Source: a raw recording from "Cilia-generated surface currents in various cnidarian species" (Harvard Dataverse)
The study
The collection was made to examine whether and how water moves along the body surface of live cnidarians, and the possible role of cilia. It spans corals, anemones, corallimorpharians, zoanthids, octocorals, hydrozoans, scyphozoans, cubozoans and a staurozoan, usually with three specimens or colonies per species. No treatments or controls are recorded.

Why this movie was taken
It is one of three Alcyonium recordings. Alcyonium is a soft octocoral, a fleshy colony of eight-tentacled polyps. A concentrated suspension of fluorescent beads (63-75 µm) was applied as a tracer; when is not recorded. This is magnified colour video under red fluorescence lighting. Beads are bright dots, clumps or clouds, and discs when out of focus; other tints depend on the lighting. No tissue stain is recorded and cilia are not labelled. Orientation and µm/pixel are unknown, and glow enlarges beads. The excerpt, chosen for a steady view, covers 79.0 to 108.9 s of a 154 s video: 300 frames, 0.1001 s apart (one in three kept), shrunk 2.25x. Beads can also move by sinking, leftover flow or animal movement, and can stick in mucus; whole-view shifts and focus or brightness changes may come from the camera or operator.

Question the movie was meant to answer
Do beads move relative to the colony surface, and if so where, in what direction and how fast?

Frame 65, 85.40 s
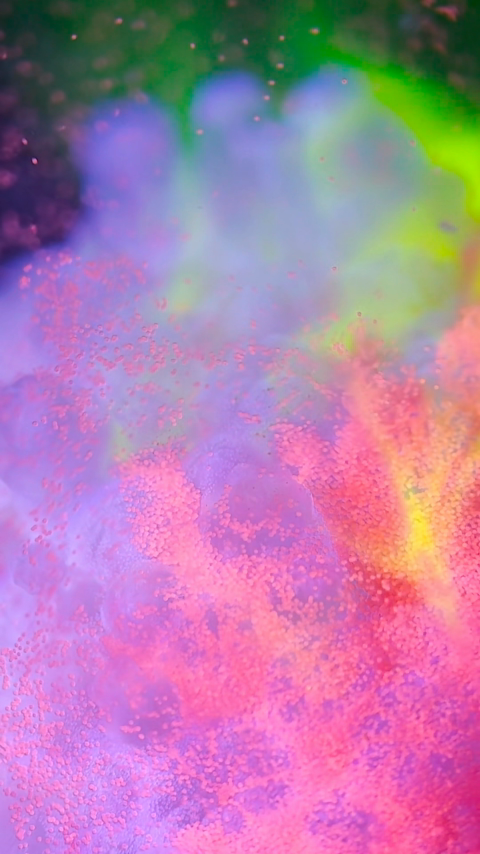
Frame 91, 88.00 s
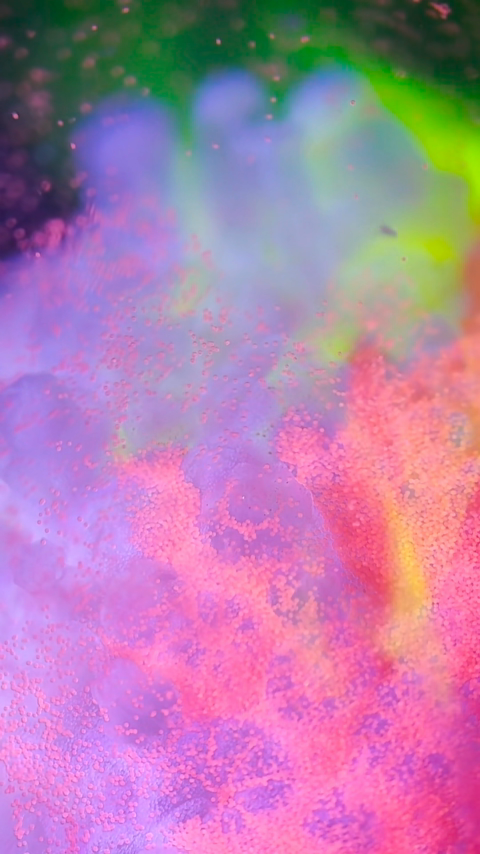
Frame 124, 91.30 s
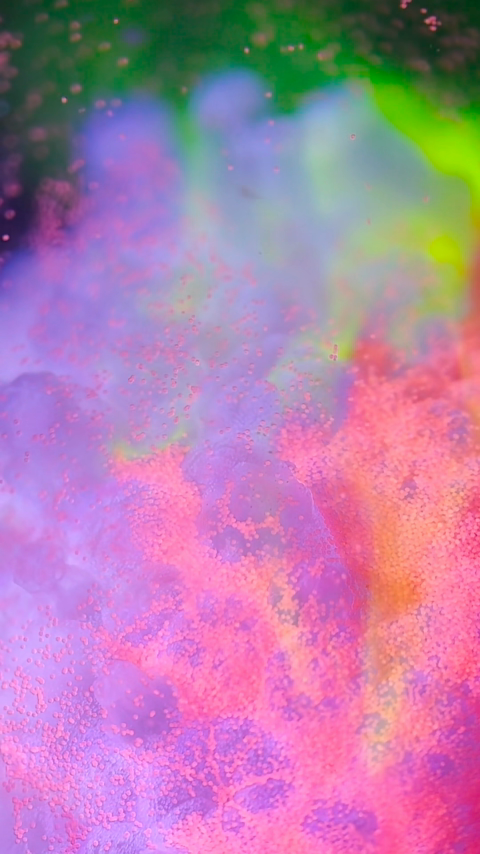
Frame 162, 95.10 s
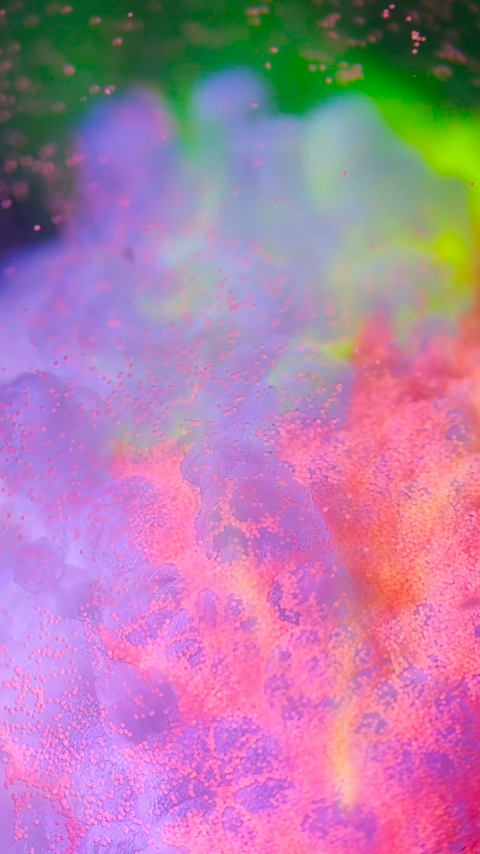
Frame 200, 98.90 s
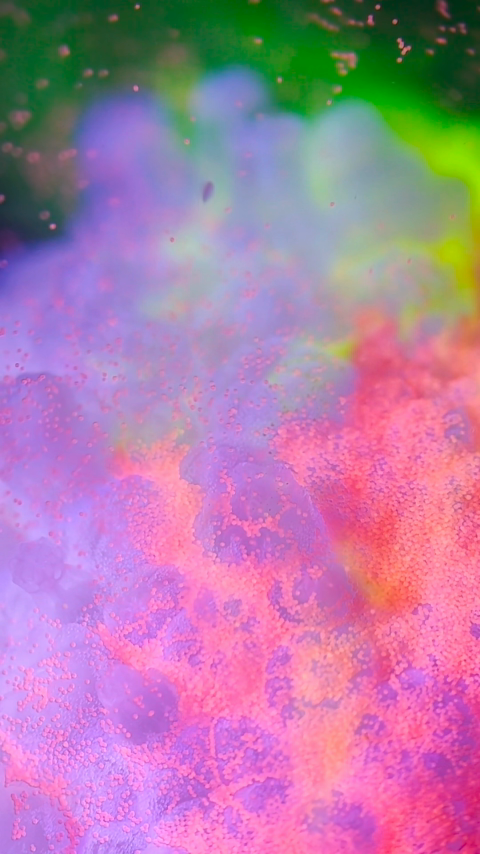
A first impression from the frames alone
Repeated rosettes: nearly bare lobes separated by bead-filled creases and a bead-filled centre. Seen: many rounded patches carry bead-poor petals with beads between them and at the centre. They hold position for over 20 s and none opens. Established: octocoral polyps have eight-fold symmetry. Inference: these are probably withdrawn polyps, with beads marking the folds. Beads may lie in creases because they roll downhill, because mucus gathers there, or because epidermal cilia sweep them off the petals. Ciliary sorting would be directly relevant to the study, but no bead is seen travelling from petal to crease.

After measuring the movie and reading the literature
Tracer beads outline closed eight-part soft-coral polyps
On a soft coral, tracer beads leave the lobes of closed polyps fairly bare and fill the grooves between them, drawing rosettes that are eight-part in four of the six measured, and no sweeping of beads into the grooves was detected later in the clip.

The cause is not testable here. The clip starts at 79 s, so bead landing is not shown, and there is no inert cast, cilia-arrested animal or height map. What follows separates what is seen from what is inferred.

Seen: on this Alcyonium colony, beads lie in creases between fairly bare lobes in rounded patches that keep their place from about frame 60. Of six patches measured, four have a bead-filled centre; the other two have a dome with beads around it. Averaging did not create the pattern, since single frames show it, and three movies share it.

The patches are probably polyps. Four of six give eight evenly spaced creases when centre and radius may vary slightly; the same search gives eight in 5 of 120 control trials. At fixed centres only two of six give eight, and none at the strict threshold in the last window. Colonies #1 and #2 show similar mounds by eye, with domes rising from some, but 0 of 3 measured there gave eight. 'None opens' is right for tentacle crowns and misses partly everted polyps.

Why are lobes bare? At frames 120-300, 339 tracks that began on lobes showed no net drift to creases; 17 tracks crossed into creases and 26 crossed out. Drifts slower than roughly 0.2 px/s are poorly detected. Against this reading, all tracks at frames 120-200 drift 0.053 +/- 0.023 px/s toward creases, although lobe tracks alone average -0.014. Between frames 41 and 121 lobes lost beads beyond what focus explains. Tracks then moved toward the later pattern, but that test is biased, and against the starting pattern the drift vanishes.

Cilia are an unlikely cause. The source paper, opened in passages, reports no surface currents in Alcyonium and no surface cilia in six other octocoral genera; Alcyonium itself was not stained. Mucus is less clear. In colony #2 a jet emptied the lower carpet's creases (cover 0.809 to 0.016), but deeper gaps and one pit kept many beads, through shelter or stickiness.

Inferred: sinking beads rest in low places of a lobed surface, perhaps helped by some mucus and polyp movement. The nearest paper, PMC13111671, already covers the lack of flow; only the rosette description is left as new. It is an ordinary result, useful as a caution that sorted beads need not mean ciliary transport.

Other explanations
Ciliary sweeping from lobe to crease: about 0.03. For: early lobe clearing; early lobe tracks drift 0.275 px/s (median, 94 tracks) toward the later pattern, a biased test; 0.053 +/- 0.023 px/s for all tracks at frames 120-200. Against: early drift is -0.04 for 61 lobe tracks against the starting pattern; no drift at frames 120-300; the paper reports no surface currents in Alcyonium and no surface cilia in six other octocoral genera. Alcyonium cilia were not stained.
Mucus holding beads in creases as main cause: about 0.10. For: beads stayed in deep gaps and one central pit after the jet; the paper says beads adhered to animals. Against: lower-carpet creases were emptied (0.809 to 0.016), though a strong jet might break weak mucus.
Polyp movement (lobes bulging and shedding beads) as main cause: about 0.05. For: early clearing and changing domes. Could contribute.
Optical artefact: under 0.01. Single beads are resolved, green is unsaturated, and three movies show the pattern.

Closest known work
PMC13111671 (opened, passages only): same dataset and genus; reports no directed surface flow in Alcyonium, which agrees with the null drift at frames 120-300. Left as new: only the description of bead-drawn rosettes at closed polyps, and its count.
PMC10369172 (abstract seen, not opened): octocoral polyps retracting into calyces; no particles.
PMC8520688 (abstract seen, not opened): polyp activity in Alcyonium acaule; no particle pattern.
PMC8795188 (abstract seen, not opened): particles settling on a stony coral and polyp retraction; different animal, no eight-fold pattern.
Eight-fold symmetry of octocoral polyps is established knowledge.

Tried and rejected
Fourier power of polar profiles showed no isolated eight-fold peak in any of three rosettes tested; lobe tilt and uneven bead load probably hide it, so creases were counted. Strict counting at fixed centres gave 8 in 0 of 6 rosettes in the last window. Whole-carpet bead cover (0.66 to 0.58 at frames 41-121) was not used alone because focus changes. Early tracks scored against the late pattern suggested flow into creases; the starting pattern removed it. My first statement that the jet removed nearly all beads was too wide: it holds for the lower carpet, while 26% of red area over the whole view stayed red. Injected drifts of 0.2 and 0.5 px/s raised the measured mean by only 0.10 and 0.30, so slower drift could be missed; that control was run on frames 120-200, not 120-300. Literature searches found no match.

